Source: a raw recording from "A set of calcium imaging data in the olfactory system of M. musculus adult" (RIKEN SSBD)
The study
Two-photon calcium imaging in living adult mice of sensory neurons, their axon terminals in the olfactory bulb, and mitral/tufted cells, comparing activity during nasal airflow and during odors at several dilutions.

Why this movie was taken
It is one of many recordings in the collection, not chosen for its content, and may be uneventful. A tracheotomized mouse receives artificial sniffing (one cycle per 0.6 s, inferred) and para-anisaldehyde 1:100 (dilution inferred from the file name). GCaMP3 (brighter when calcium rises) is in mitral/tufted cells, probably dendrites in glomeruli (inferred). Both panels show the same 509 x 509 µm field. Left: fluorescence in gray. Right: dF/F against the mean of 48-53 s; black no change, red to yellow to white increase, blue to cyan decrease. 88 frames, 0.429 s apart, 3-frame running mean, from 39.9 to 77.3 s of an 81 s recording. Stimulus times are not recorded; odor onset near 55 s is inferred from other trials of the series. No motion or bleaching correction; single sniffs cannot be resolved, and fast flicker or banding may be aliasing.

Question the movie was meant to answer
Does mitral/tufted cell calcium change around the presumed odor period, and if so where, when and in which direction?

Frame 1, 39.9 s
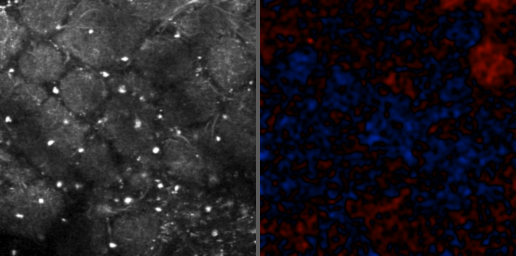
The mitral and tufted cells here are the output neurons of the olfactory bulb. Each typically sends one apical dendrite into a single glomerulus, where it meets axons of sensory neurons that share one odorant receptor. The rounded, finely textured patches, mostly about 85-125 µm across, are probably these glomeruli filled with GCaMP3-bearing dendritic tufts. The dark seams between them probably hold unlabelled periglomerular cells and glia, and the thin fibres look like dendrites. The scattered bright spots could be labelled cell bodies or autofluorescent material; one frame cannot say which.

In other work, sensory axons excite the tufts with glutamate, while local interneurons restrain them, so an odor can raise calcium in some mitral/tufted glomeruli and lower it in others (PMC11908152). Nasal airflow alone can also drive this circuit, because many sensory neurons respond to mechanical stimulation (reviewed in PMC12506969). The experiment asks what para-anisaldehyde adds to that.

About 15 s before the presumed odor, the network is mostly near its reference level, but one glomerulus at the edge of the field holds about 11% more fluorescence than it will at 48-53 s. The excess fills its outline and stops at its border, which suggests activity specific to that glomerulus, perhaps spontaneous or airflow-driven, rather than general bleaching. Several other glomeruli sit about 5% below reference, close to noise.

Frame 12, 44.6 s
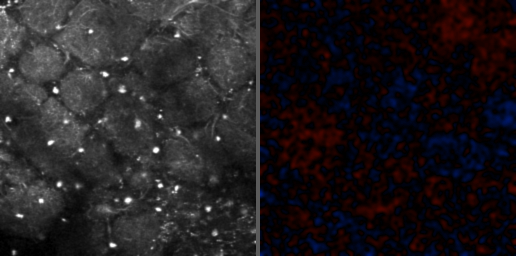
The glomerulus that began with raised calcium loses most of its excess within about a second: it is close to reference by 40.8 s and only faintly raised in some later frames. A fall this fast in one glomerulus fits the end of a burst in its mitral/tufted tufts, with pumps and exchangers clearing calcium and GCaMP3 releasing it. It argues further against bleaching, which would be slower and shared. The start of the burst was not seen, so its trigger, spontaneous or airflow, remains open.

Elsewhere the tufts drift weakly and out of step. A group of glomeruli on the opposite side of the field rises about 5% around 43-44 s and is still faintly up now. A neighbour of the first glomerulus goes from slightly below to slightly above reference, while another glomerulus at the same margin sinks about 5%. These shifts are only a few times the noise, and aliased sniffing could contribute. They set the resting variability any odor response must exceed.

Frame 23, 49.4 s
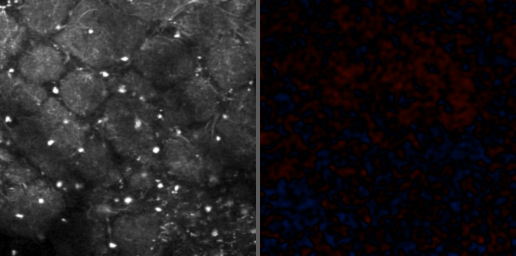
The mitral/tufted network is still in its resting, airflow-only state, about 5 s before the presumed odor, and activity appears briefly in single glomeruli. The clearest case is one round glomerulus whose tufts rise together by 6-7% around 48.5 s, filling its outline and stopping at its border, then fall nearly to reference by 49.4 s. That fits a short burst shared by the dendrites of one glomerulus, probably synchronized by common sensory input and by coupling within the tuft. Airflow or spontaneous firing could have triggered it.

The glomerular group already up at 44.6 s stays raised at 45.5 s and is back near reference by 46.3 s. A thin strand that was about 10% bright at 40-41 s brightens again, more weakly, at 45.5-46.8 s. It is perhaps a single dendrite that is active now and then, though slight focus change could mimic this. Two dim neighbouring glomeruli swing from slightly below reference at 47.6 s to slightly above now, still close to noise.

Since 48-53 s is itself the reference, small deviations now are partly built in. An odor response should outlast these one-second events.

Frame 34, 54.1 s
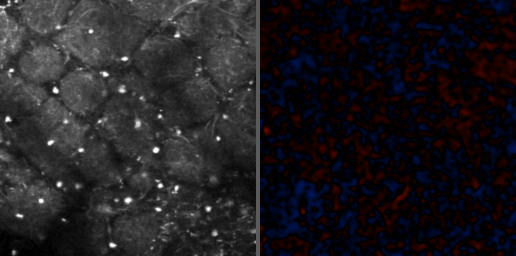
The mitral/tufted network stays at its airflow-only baseline up to the presumed odor onset, with no glomerulus moving more than about 5% from reference. One round glomerulus is faintly raised at 51.9-52.8 s and slips slightly below reference only at 54.1 s. Its neighbour, which had fired the short burst at 48.5 s, sits 3-5% low from about 50 to 53.5 s, so the tuft may be less excitable for a while after a burst, although this lies inside the reference window. A larger group of glomeruli rises weakly together at 53.2 s but has mostly faded by 54.1 s, so it is not an early odor response.

Because these shifts often span several glomeruli and reverse sign, they may partly reflect sniff-locked activity or tissue movement sampled at changing phases, rather than independent bursts.

The thin process that brightened at 40 and 46 s brightens a third time, by about 7% from 53.2 to 54.1 s. A recurrence every 6-8 s could come from one intermittently active dendrite, but a slow focus oscillation could also bring it into view. All this lies within or beside the reference window, so it mainly gives the noise level an odor response must exceed.

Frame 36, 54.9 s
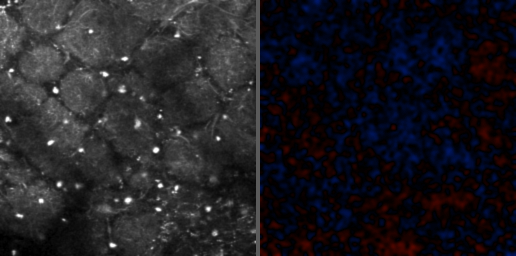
The mitral/tufted network begins to show a weak spatial pattern at the presumed odor onset, but no clear odor response yet. One round glomerulus at the field's edge stays slightly raised throughout and by 54.9 s fills most of its outline, which suggests its dendritic tufts share a small calcium rise. Meanwhile several glomeruli beside it and in the centre slip just below reference, starting in a few at 54.5 s and spreading by 54.9 s. A round glomerulus at the opposite margin and the fibre-rich zone near it are faintly up.

Less sensory drive, or inhibition from periglomerular and short-axon cells, could produce a dip shared by neighbouring tufts. Yet it crosses glomerular borders and is no larger than earlier drifts, so sniff aliasing or a small focus shift fits equally well. Because of the running mean, this frame includes data from about 55.3 s and overlaps its neighbours, so early odor input is possible, but only persistence will tell.

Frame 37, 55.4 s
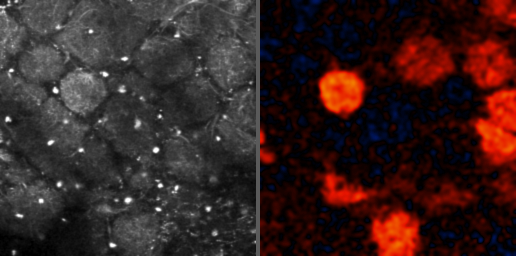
A subset of glomeruli now responds abruptly and together, as expected if odor has reached the sensory neurons. The mitral/tufted tufts of one round glomerulus rise most, enough to brighten it in raw fluorescence. Two adjoining glomeruli at the field's edge and one at another margin rise nearly as much, two more rise moderately, and a few partial patches join in. Each larger signal fills its glomerulus and stops at the border, and a dark seam separates the adjoining pair. Neither a focus shift nor airflow drift explains this well, so receptor-specific glutamate input is likely, probably amplified by coupling within each tuft.

Because the previous running mean showed almost nothing, most of the rise probably comes from the newest frame, near 55.8 s, and the averaging understates its size.

Central glomeruli stay near or slightly below reference, no lower than before, so inhibition is not shown. The weak 54.9 s pattern now looks mostly like drift: the strongest responder showed no early rise, and one dipping glomerulus has now risen.

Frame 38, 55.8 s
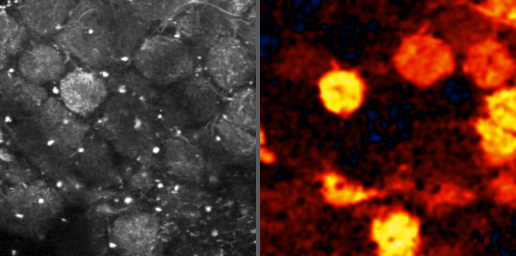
The same set of glomeruli keeps responding, and their mitral/tufted tufts gain calcium, as expected if odor-driven receptor input continues. The strongest round glomerulus, the adjoining pair and the one at another margin all rise well above 55.4 s and keep sharp borders. The running mean now includes a second responding frame, so a step at about 55.4-55.8 s could produce much of this growth.

The larger moderate responder was clearly weaker than its neighbour and now matches it, at about 38%. That suggests a slightly later or slower rise, perhaps from lower receptor affinity. However, if the frame is scanned line by line over its 0.43 s, glomeruli scanned at different moments will also seem to start at different times. A short process leaving its edge also brightens, perhaps a dendrite. A glomerulus beside the strongest one joins faintly, and a weak diffuse rise elsewhere may be out-of-focus neuropil.

A compact patch between responders stays slightly below reference and is now more uniform. Interneuron-mediated lateral inhibition could do this, but the dip is still small, so persistence must decide.

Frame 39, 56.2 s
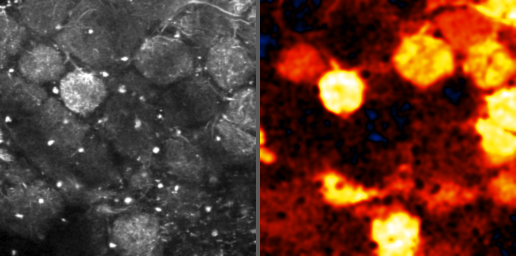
More glomeruli are recruited while the early responders keep gaining calcium, so the mitral/tufted response now spreads in time as well as space. The strongest glomerulus and the round one at the opposite margin climb further, to about 120%, but a step now filling the running mean could explain much of that. The two moderate responders rise proportionally more, from 38 to 66%, which supports a slower or later build-up, although scan order within the frame could account for part of the lag. The strongest one's neighbour, barely raised before, now fills its outline, and a glomerulus between the two moderate responders joins too. These latecomers probably receive weaker or slower receptor input that needs another sniff or two to drive their tufts, though delayed release from inhibition is possible.

An elongated partial patch near the round glomerulus at the opposite margin also rises, from about 50 to 70%. Thick fibres near the smaller moderate responder nearly double their excess, and a short process between the strongest glomerulus and its neighbour brightens. These are probably dendrites sharing the activity of their tufts.

The below-reference patch between responders shrinks rather than deepens, weakening the case for lateral inhibition there. Quiet tissue across the field is up about 7%, so scattered or out-of-focus light from bright neighbours could mask a dip.

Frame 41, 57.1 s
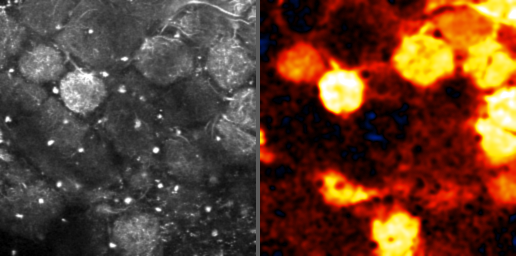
Excitation now stops spreading, and the responding glomeruli separate into tufts that hold their calcium and tufts that already lose it. The two moderate responders, the glomerulus between them and the strongest one's neighbour rise until 56.7 s and then hardly change. Their late recruitment is therefore over about a second after the first response, except for a small further gain in the neighbour and the smaller moderate responder. The strongest glomerulus and the adjoining pair hold their level, although the display's upper limit could hide a small further rise.

The round glomerulus at the opposite margin falls from about 117 to 101%, the elongated patch from 70 to 61%, and one small patch at another edge by more than a third. Falling receptor input, or interneuron feedback onto axon terminals and tufts, could end these responses early while the odor presumably continues.

The diffuse signal around the lower glomeruli also weakens, perhaps as out-of-focus neuropil quiets or the sniff phase shifts. Below-reference specks persist centrally and spread a little below the strongest glomerulus, but remain too small to show inhibition.

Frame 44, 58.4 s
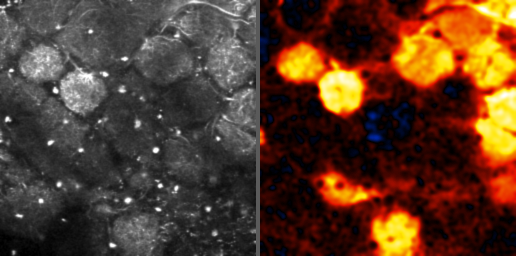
The response is splitting further, with one late glomerulus still gaining calcium while most others pass their peak. The strongest one's neighbour rises from about 45 to 64% by 58.4 s, even as the strongest glomerulus falls from 128 to 102%. Movement or a bulb-wide change would not readily produce opposite trends in adjoining tufts; separate receptor inputs probably do.

Most other responders lose about a fifth of their signal over the same second: the larger moderate responder, both members of the adjoining pair, the round glomerulus at the opposite margin and the elongated patch. The smaller moderate responder loses somewhat less, and the glomerulus between the moderate pair holds. Receptor adaptation or interneuron feedback could cause these declines, although odor offset is not known. Late recruitment does not guarantee a lasting response, since the larger moderate responder falls with the early ones.

The below-reference specks beneath the strongest glomerulus have expanded into a persistent, broken ring about the size of a glomerulus. This strengthens the case for local suppression, perhaps of tufts inhibited by periglomerular or short-axon cells. The dip remains shallow, about 3%, and fading diffuse signal around it could simply be unmasking it.

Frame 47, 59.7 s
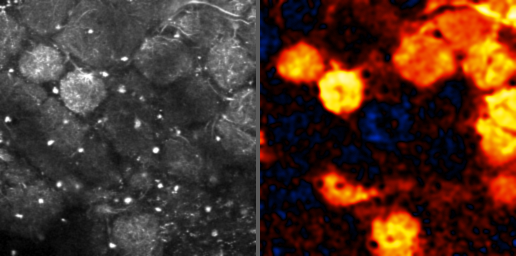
The response is now in general decline. The strongest one's neighbour has reversed its rise and dims, so it too has passed its peak. The larger moderate responder and both members of the adjoining pair lose about a quarter of their calcium signal in 1.3 s. The strongest glomerulus, the smaller moderate responder and the glomerulus between the moderate pair lose about a sixth. Decay therefore differs between glomeruli only modestly, probably through differences in receptor input, adaptation or interneuron feedback.

The broken ring fills toward a whole-glomerulus patch about 5% below reference, and its unchanged centre lies near a bright spot that may be insensitive to calcium. The tissue around it is still slightly above reference, and most quiet tissue is only returning toward its pre-odor level as the diffuse signal fades. A dip confined to one glomerulus therefore favours suppression of selected tufts, probably by local interneurons, and suppressed mitral/tufted glomeruli beside excited ones are known from other work (PMC11908152). A small patch beside the larger moderate responder also dips by 4-6%. Other faint dips are no larger than noise.

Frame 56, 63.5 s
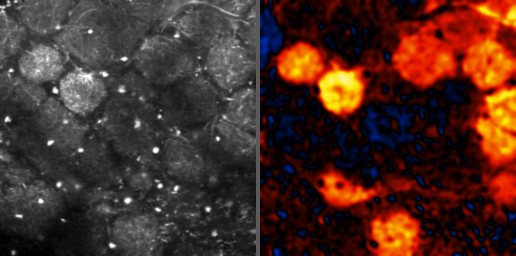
The response settles into a slow, uneven decline, and eight seconds after it began most responding mitral/tufted tufts still hold raised calcium. The early burst in this movie cleared within about a second, so calcium clearance and GCaMP3 kinetics alone should not sustain this. Continued receptor input, from odor still present or lingering in the mucosa, probably keeps driving the tufts, perhaps helped by recurrent excitation within each glomerulus.

The strongest glomerulus loses only about a tenth of its signal. The adjoining pair, both moderate responders and the round glomerulus at the opposite margin each lose roughly a fifth, with no abrupt step. The glomerulus between the moderate pair fades furthest, by nearly half. The strongest one's neighbour brightens again to about 65% at 61.0 s before falling back to near 50%, so its drive fluctuates independently of the others. Adaptation of sensory neurons, which lowers glomerular responses during prolonged odor in other work (PMC4585128), and interneuron feedback could both produce the decline.

The main below-reference patch persists at 3-5% below reference, broken in places but not clearly recovering. A sustained dip that lasts as long as its neighbours' excitation fits ongoing inhibition. The small dip beside the larger moderate responder lasts too, and stays shallow.

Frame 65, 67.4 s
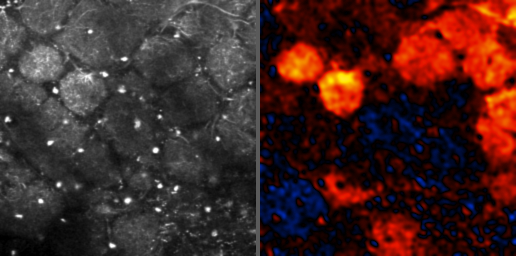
The slow decline gives way to a coordinated drop. Until 66.6 s most responding tufts fade only gradually. By 67.4 s the strongest glomerulus, the adjoining pair, the smaller moderate responder, the round glomerulus at the opposite margin and the elongated patch have all lost calcium within about a second. Such shared timing suggests that common drive weakened, perhaps because odor delivery ended, though its timing is unknown. The round glomerulus and elongated patch lose almost half while the larger moderate responder barely changes. Glomeruli nearer one end of the field fall first, so part of this order may come from the line-by-line scan.

The strongest one's neighbour dips at 64.8 s, recovers, then loses a little by 67.4 s, while the glomerulus between the moderate pair rises slightly. A glomerulus at the margin beyond that neighbour, silent during the main response, has been gaining calcium slowly since about 63 s and is now about 9% up. These exceptions argue against a uniform brightness change and may reflect lingering input or release from inhibition.

A large dim glomerulus, only patchily low at 66.1 s, now falls about 7% below reference across nearly its whole outline. This is the best candidate yet for selective suppression, by local interneurons or loss of airflow-driven input. The central dip continues at about 3-4%, more broken and spread out.

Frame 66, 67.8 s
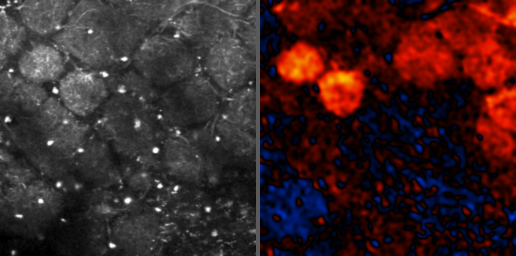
The coordinated fall continues and widens, as expected if the common receptor drive is being withdrawn. Because each running mean shares most of its data with the last, this further step probably reflects a real drop between about 67.0 and 68.2 s. The mitral/tufted tufts of the strongest glomerulus, both moderate responders and the adjoining pair each lose roughly a quarter to a third of what remained. The round glomerulus at the opposite margin and the elongated patch fall nearly to reference. The glomerulus between the moderate pair now dims by half, so its slight rise was brief.

Only the strongest one's neighbour holds almost level. Its tufts may still receive lingering odor through sensitive receptors, or sustain activity by recurrent excitation, so odor offset remains a guess. The marginal glomerulus beyond it moves the other way, rising to about 13% as the rest fall. That is what release from inhibition, or an input excited by the end of the odor, would look like.

The large dim glomerulus stays below reference across its outline, modestly supporting suppression or loss of tonic input. The central dip breaks up, as expected if inhibition from its neighbours fades with their excitation, but it is now close to noise.

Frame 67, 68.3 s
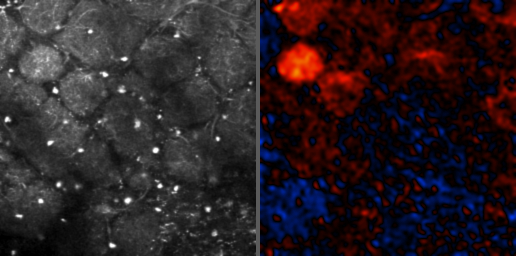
Most of the remaining response now collapses together, as expected if the shared receptor drive has largely stopped. The adjoining pair, the smaller moderate responder and the glomerulus between the moderate pair reach near reference, while the strongest glomerulus and the larger moderate responder keep about 10%. The running mean compares data from about 67.4 s with new data from 68.7 s, so the fall took roughly a second in all. GCaMP3 can follow that, since its signal decays in about 0.2 s in beating heart cells (PMC4630588). The bright spots keep their place and brightness, so lateral movement does not explain the collapse. Odor offset fits best, but remains inferred.

The strongest one's late-recruited neighbour stays high across its whole outline, so this is no uniform brightness loss. Its tufts may have a more sensitive or slowly released receptor input, or sustain themselves by recurrent excitation. The marginal glomerulus beside it climbs to about 17%, against the general fall. In other work some neurons around glomeruli fire at odor offset (PMC3578271), and this tuft could be excited or disinhibited in the same way.

A curved strand stays raised inside the larger moderate responder, perhaps one active dendrite or a slight focus shift. The large dim glomerulus stays below reference, so its suppression has not ended with the others' excitation.

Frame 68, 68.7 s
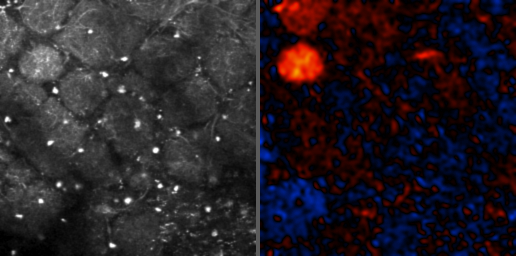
The odor-evoked response finishes collapsing in most glomeruli, and some tufts now slip slightly below their pre-odor calcium. The strongest glomerulus, still modestly raised at 68.3 s, loses its excess and turns faintly negative, as do the smaller moderate responder and the adjoining pair. Much of this step may be the earlier fall completing, as the last higher frame leaves the running mean. The shallow undershoot could reflect inhibition or receptor adaptation outlasting the excitation, but it is close to drift.

The late-recruited neighbour stays undiminished to its border. The marginal glomerulus beside it peaks at about 18%, having gained most of its calcium while the main responders lost theirs. The two probably have different causes: persistent drive in the neighbour, from lingering odor at sensitive receptors or recurrent excitation, and an offset response or release from inhibition in the marginal one.

The curved strand stays raised as the tuft around it fades. A small sideways shift of the tissue would not brighten it, so one dendrite still active is more likely, though a change of focal depth remains possible. The large dim glomerulus remains about 10% below reference across its outline, so its suppression or lost input has now lasted over a second beyond the main fall's start.

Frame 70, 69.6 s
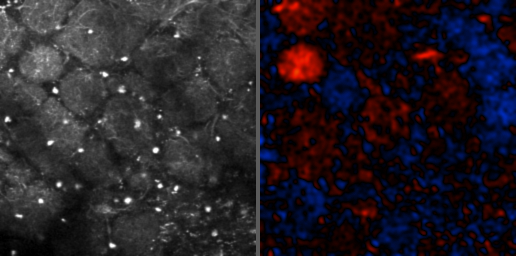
The odor-evoked activity now gives way to a weak after-phase in which different glomeruli move in opposite directions. The late-recruited glomerulus finally loses calcium steadily across its whole outline, though it stays clearly raised. Its delayed, gradual fall fits drive that outlasts the others, perhaps odor slowly leaving sensitive receptors, but recurrent excitation running down could look the same. The marginal glomerulus that rose at the collapse declines too, so its response was transient.

Next to the late-recruited one, the formerly strongest glomerulus sinks to about 7% below reference until the dip fills its round outline. The undershoot was close to drift at 68.7 s; its shape now favours real suppression of that tuft. Other former responders dip as well: the smaller moderate one by about 11%, and the adjoining pair by about 14% in one member and 7% in the other. Adapted sensory neurons may respond less to airflow, or local inhibition may outlast the odor.

The large dim glomerulus recovers patchily toward reference by 69.6 s, so its suppression is easing. The central glomerulus, which was below reference during the odor, rises about 5% within its border, possibly through release from inhibition, although this is no larger than earlier drifts. The curved strand persists.

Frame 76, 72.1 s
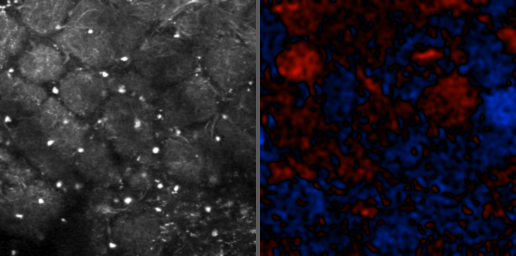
The after-phase now becomes more glomerulus-specific. The tufts of one glomerulus beside the larger moderate responder, about 4% up at 69.6 s, gain calcium unevenly until by 71.7-72.1 s a rise of 6-7% fills their outline. Coming about four seconds after the main fall, this could be rebound from inhibition or renewed airflow-driven firing; it is still weak, so spontaneous activity is possible too.

Beside it at the field's margin, one member of the adjoining pair deepens from about 14 to 18% below reference and stays low, while the dip in the smaller moderate responder shrinks somewhat. The strongest pre-fall responses were not uniformly the ones to undershoot most, so this probably reflects less input or more inhibition in that glomerulus alone.

The formerly strongest glomerulus stays 5-8% below reference throughout, so its undershoot outlasts the collapse by several seconds. Its late-recruited neighbour falls, partly rebounds, then falls again, suggesting fluctuating residual drive. The central glomerulus's faint rise lasts until about 71.3 s and then fades, weakly supporting a brief release from inhibition there.

The curved strand holds its excess until about 71 s and has lost roughly a quarter of it by 72.1 s. A slow decay confined to one process fits a single dendrite whose activity is running down, though a small change of focal depth remains possible.

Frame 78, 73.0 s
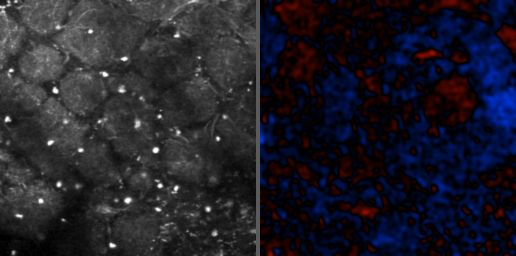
The late-recruited glomerulus now loses most of its remaining excess, so the last strong trace of the odor response is nearly gone. Its tufts are clearly raised at 72.1 s but only faintly and patchily so at 72.6 s, with little change by 73.0 s. A step this large in one running mean suggests that much of the excess came from a brief burst near 71.7 s, now leaving the average. That favours intermittent firing, perhaps driven by traces of odor or by airflow, over smoothly decaying calcium.

The glomerulus beside the larger moderate responder keeps its rise at 72.6 s, then weakens and fragments by 73.0 s. The curved strand declines only slightly, so it is not following that tuft.

One member of the adjoining pair stays low, about 19% below reference, while a shallower dip spreads through tissue around it, crossing glomerular borders. Broad loss of drive or a focus change could contribute there. Bleaching is a poor explanation for the deep dip, because the bright spots and most quiet tissue stay within about 1% of reference. The formerly strongest glomerulus also remains 5-6% low.

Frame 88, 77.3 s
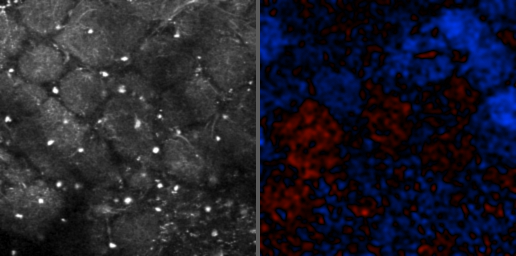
The odor response gives way to episodic, glomerulus-by-glomerulus activity. The late-recruited glomerulus, which seemed nearly spent, fires again: its tufts rise to their border by 73.9 s and are back near reference by 75.2 s. This repeat supports intermittent firing, probably driven by airflow, residual odor or spontaneous activity.

The glomerulus beside the larger moderate responder refills its outline and stays 5-6% up until 76.4 s, then breaks up by 77.3 s. At about five seconds, this is a sustained rise; rebound or renewed sensory drive could explain it. The curved strand fades by 75.2 s and partly returns, so it may be one intermittently active dendrite, although focus change is still possible.

The formerly strongest glomerulus stays 7-9% low across its outline, and one member of the adjoining pair about 20% low. The bright spots and most quiet tissue remain near reference, so prolonged inhibition or reduced input is more likely than bleaching. Adapted sensory neurons are one candidate, since prolonged odor can reduce glomerular responses through the periphery (PMC4585128).

At 77.3 s the glomerular group next to the formerly strongest one rises by about 7%, much as it did at 43-45 s before the odor, so this looks like recurring background activity rather than an after-effect. Tissue around both moderate responders dips further; with no later frames, its persistence cannot be tested.

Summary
Each glomerulus gathers axons from sensory neurons sharing one odorant receptor, and they excite mitral/tufted dendritic tufts there. Local interneurons can restrain those tufts. From 39.9 to about 54.9 s, with airflow only, the tufts showed weak drifts of about 5% and brief bursts in single glomeruli, the largest about 11%. The one raised at 39.9 s later became a moderate odor responder.

At 55.4 s a subset rose abruptly, each within its own border, and the strongest reached nearly 130%. Others had joined by 56.7 s, and one late-recruited glomerulus was still rising at 58.4 s. Most then declined steadily but stayed raised until about 66.6 s, probably through continued receptor input. From 67.4 to 68.7 s most collapsed together, probably because odor drive ended.

The late-recruited glomerulus outlasted them, fading largely by 73.0 s and firing again near 73.9 s. A marginal glomerulus beside it rose only as the others collapsed, peaking near 68.7 s. Several former responders fell below reference and stayed there, while one quiet glomerulus was slightly raised from about 71 to 76 s.

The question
Mitral/tufted calcium rises around the presumed odor period: the movie shows this clearly. It starts at 55.4 s, peaks around 56.2-57.1 s in most responders, is still strong at 59.7 s, and has mostly gone by 68.3 s. It occurs in selected glomeruli and far exceeds baseline activity. Two repeat trials of the same odor and field give nearly the same map and timing. Differences in onset or offset below about half a second follow position in the field, so line-by-line scanning may cause part of them.

Decreases are answered partly. A central glomerulus dips by up to about 5% during the response, weakly and less so in one repeat. A large dim glomerulus dips by 7-10% around the collapse. Former responders then stay 5-20% low. The later two recur in both repeats. Bright spots and quiet tissue hardly change, so bleaching is unlikely to explain them, but focal drift is not excluded. Attribution to para-anisaldehyde is also partial: the stimulus times are inferred, and no odor-free trial was available.

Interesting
The late-recruited glomerulus, beside the strongest responder, peaks later and stays bright after the others collapse (68.3 s), in all three trials. Its receptor may release odor slowly, or recurrent excitation may sustain it. The timing is fairly certain, the cause is not. Imaging sensory terminals and tufts together across dilutions would separate these.

After the collapse, glomeruli diverge reproducibly. The strongest responder, the smaller moderate one and part of the adjoining pair undershoot. The marginal glomerulus shows an offset-like rise, the central one a faint rise after its dip, and one curved process stays active for several seconds. Adaptation, prolonged inhibition and release from inhibition could all contribute. That these changes follow the stimulus is moderately certain, their cause is not; odor-free controls, varied odor durations and GABA receptor blockade would test it.

A thick process near the smaller moderate responder is much brighter at 59.7 s than at 39.9 or 68.3 s. It peaks and collapses together with the responding glomeruli, so it is probably a dendrite or bundle active with them rather than a focus artefact. Confidence is moderate; a calcium-insensitive second label and faster volumetric imaging would decide.

